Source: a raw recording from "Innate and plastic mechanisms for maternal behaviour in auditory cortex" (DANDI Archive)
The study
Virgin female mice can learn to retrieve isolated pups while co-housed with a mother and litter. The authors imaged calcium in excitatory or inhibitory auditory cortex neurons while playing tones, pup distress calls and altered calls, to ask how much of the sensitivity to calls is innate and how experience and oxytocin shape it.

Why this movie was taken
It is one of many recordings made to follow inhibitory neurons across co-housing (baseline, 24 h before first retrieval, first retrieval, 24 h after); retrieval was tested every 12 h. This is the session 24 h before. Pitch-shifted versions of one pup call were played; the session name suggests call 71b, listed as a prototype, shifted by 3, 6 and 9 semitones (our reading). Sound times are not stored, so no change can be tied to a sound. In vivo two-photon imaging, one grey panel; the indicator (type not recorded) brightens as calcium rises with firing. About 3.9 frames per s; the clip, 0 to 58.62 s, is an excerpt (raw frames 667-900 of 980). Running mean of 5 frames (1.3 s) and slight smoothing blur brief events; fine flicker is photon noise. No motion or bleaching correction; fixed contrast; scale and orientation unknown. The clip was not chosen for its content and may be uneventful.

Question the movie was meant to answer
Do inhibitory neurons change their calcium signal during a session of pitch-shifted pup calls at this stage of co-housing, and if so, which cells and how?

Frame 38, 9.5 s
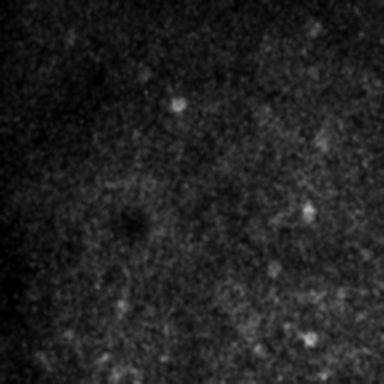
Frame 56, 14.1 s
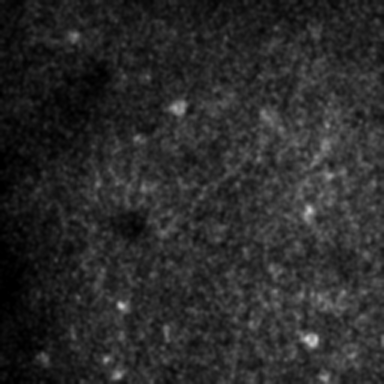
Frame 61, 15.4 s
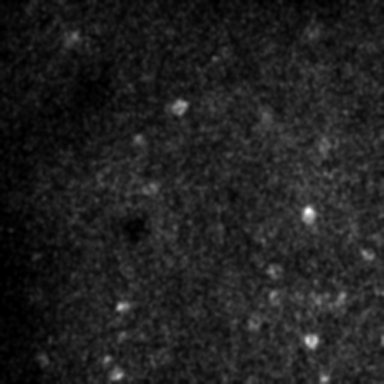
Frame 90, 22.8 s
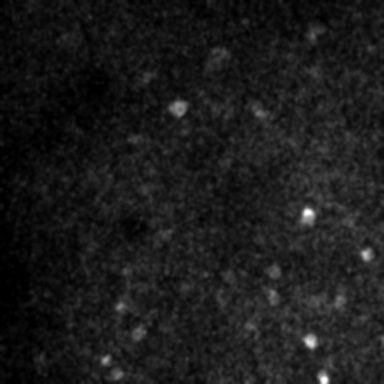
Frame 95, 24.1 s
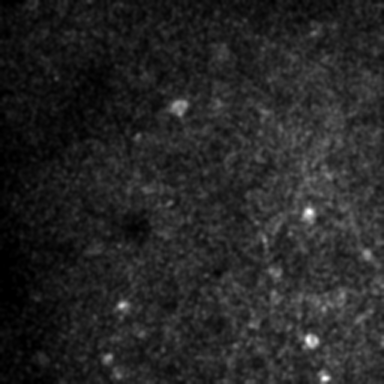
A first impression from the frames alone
Six brief network-wide calcium pulses recur every 10.2 s while most somata stay unchanged. Seen: diffuse signal peaks near 4.1, 14.3, 24.6, 34.8, 45.1 and 55.3 s, and neurites appear in several pulses. Most somata keep their brightness, and the round dark patch and far-left margin stay dark, so a uniform light leak is unlikely. Inference: a scheduled trigger, probably the call or a movement it evokes, loads calcium into dendrites and axons of labelled interneurons with little somatic response in this plane. The split between processes and somata is the unexplained part: it could reflect subthreshold or local dendritic calcium, or axons of cells outside the plane.

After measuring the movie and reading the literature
Trial-timed pulses in neurites, few cell bodies
In one mouse's auditory cortex, the fine processes of labelled inhibitory neurons brightened together six times, exactly 10.24 seconds apart and probably once per sound trial, while only 4 of 21 measured cell bodies brightened reliably with them.

Two limits come first. No sound times, silent trials or movement video exist for this clip, so the trigger is inferred; and no neurite was traced to its cell body, so the mechanism is untested.

What is seen: the indicator is in inhibitory neurons, and the haze between the bright cell bodies comes from labelled processes. Six of six times, that haze brightens by 20-65% at peaks exactly 40 frames (10.24 s) apart. A round vessel-like patch stays flat (4%) while its surroundings gain 29%, and bright soma A barely changes, which argues against a light leak or a gain change. Not every dark area stays dark: a second one rises 40%, like its surroundings, and the far-left margin rises 14%. Fine structure recurs from pulse to pulse, and no rigid shift is locked to the pulses. A running mean of five frames could not create this rhythm, though it could hide brief somatic events.

Raw frame numbers place each clip on its recording's clock. Five of five other movies are brighter at the same phase of a 40-frame block, with p about 0.0002-0.0003 using one clip per other mouse. Against this, 40 frames is the best period in only two of the five. Recording lengths of 980, 1220 and 2020 frames equal 40N+20. In mouse NV25 the large pulse falls on every third trial in both clips (exploratory p 0.007), as three rotating pitches would give; the main movie shows no such cycle (p 0.33). A trial clock is very likely, the call is the likely trigger, and a movement evoked by the call is not excluded.

Four of 21 cell bodies rise reliably with the pulses, at every neuropil correction from 0.3 to 1; without correction it is seven. The average of the 20 cell bodies other than the strongest is at chance with a correction of 0.7 but 0.44 units without correction, against 2.64 for the neuropil. A small shared somatic rise is therefore possible. In NV25, 9 of 25 and 5 of 25 bright spots join both large pulses, against 2 of 25 here, so whether mice truly differ is not settled.

The simplest account is that neuropil pools the processes of many labelled cells, mostly out of plane, and so is more reliable than a few local cell bodies. The nearest opened paper, PMC5519560, shows this in visual cortex; PMC6338468 shows neuropil of a single cell type reporting collective spiking. What remains new is a single-mouse case in inhibitory neurons of auditory cortex. The source paper could not be opened.

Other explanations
1. Local or subthreshold dendritic calcium, or axonal calcium without somatic firing, in these cells (about 20%). For: 17 of 21 somata do not rise. Against: processes untraced; soma E brightens together with an attached process. Needs tracing: not possible in one plane.
2. Sound-evoked movement or arousal as main cause (about 15%). For: also trial-locked; no behaviour record. Against: no displacement locked to pulses; the largest displacement is off-pulse. Rigid shift is only a proxy for movement.
3. Brain motion or focus change (under 5%). For: similarity dips at several pulses. Against: vessel and bright soma A hold steady, structure recurs.
4. Light leak or gain change (under 3%). For: second dark area and far-left margin do rise. Against: round patch flat, soma A nearly flat.
5. Spontaneous slow oscillation (under 3%). For: off-schedule rises. Against: same clock phase across mice.
6. Soma insensitivity or over-subtraction (about 10% contribution). For: B is at the display ceiling in 22% of samples; 7 of 21 rise unsubtracted. Against: 4 of 21 at every factor from 0.3 to 1; most somata are below ceiling and many show large transients at other times.

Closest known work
Nearest, opened: PMC5519560, mouse V1 layer 2/3: neuropil responses to gratings are stronger and more reliable than adjacent somata and coherent over at least 200 um. Same: stimulus-locked coherent neuropil outdoing somata. Differs: vision, mixed neuropil, interneurons excluded.
PMC6338468 (opened): indicator only in striatal cholinergic interneurons; neuropil pulses sum the network's spiking and precede somata; synaptic input without spikes gave no dendritic signal. Differs: striatum, no sound.
Left as new: only that a comparable neuropil-over-soma response appears with label restricted to inhibitory neurons in auditory cortex, in 1 mouse at 1 stage.
PMC6664352 (opened): review, lower calcium signal per spike in interneurons, neuropil contamination of somata. PMC7331716 (opened): auditory cortex, in the passage found neuropil is only subtracted. PMC3949116 (opened): no match for neuropil. PMC8387235 (opened): co-housed virgins, bulk photometry of call responses. PMC13321355 (opened): whole-brain c-Fos. PMC6795264 (tried): not available.

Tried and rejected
Light leak, gain change, rigid motion and photon noise as causes. First patch mask was misplaced; corrected in a check. Automatic soma picking at low threshold (164 peaks) appeared to pick mostly neurites and was dropped for 21 hand-picked somata. Apparent 'suppression' of some somata (e.g. A, z -4.0 at 0.7) is not claimed, because A's raw change is +16. A three-trial cycle in the main movie: absent (p 0.33). The earlier p of 5e-6 over five movies treated two clips of one mouse and one of the main mouse as independent; replaced by one clip per other mouse. The earlier claim that the split is absent in NV25 is withdrawn: 9 of 25 and 5 of 25 somata join, a minority. PROCESSING: a 5-frame running mean widens pulses and lowers peaks but cannot create a 40-frame rhythm; it can hide somatic events under about 1 s. Fixed contrast saturates the brightest somata and clips dark pixels. The excerpt (6 of about 24 trials) limits the count; raw frames were not available.

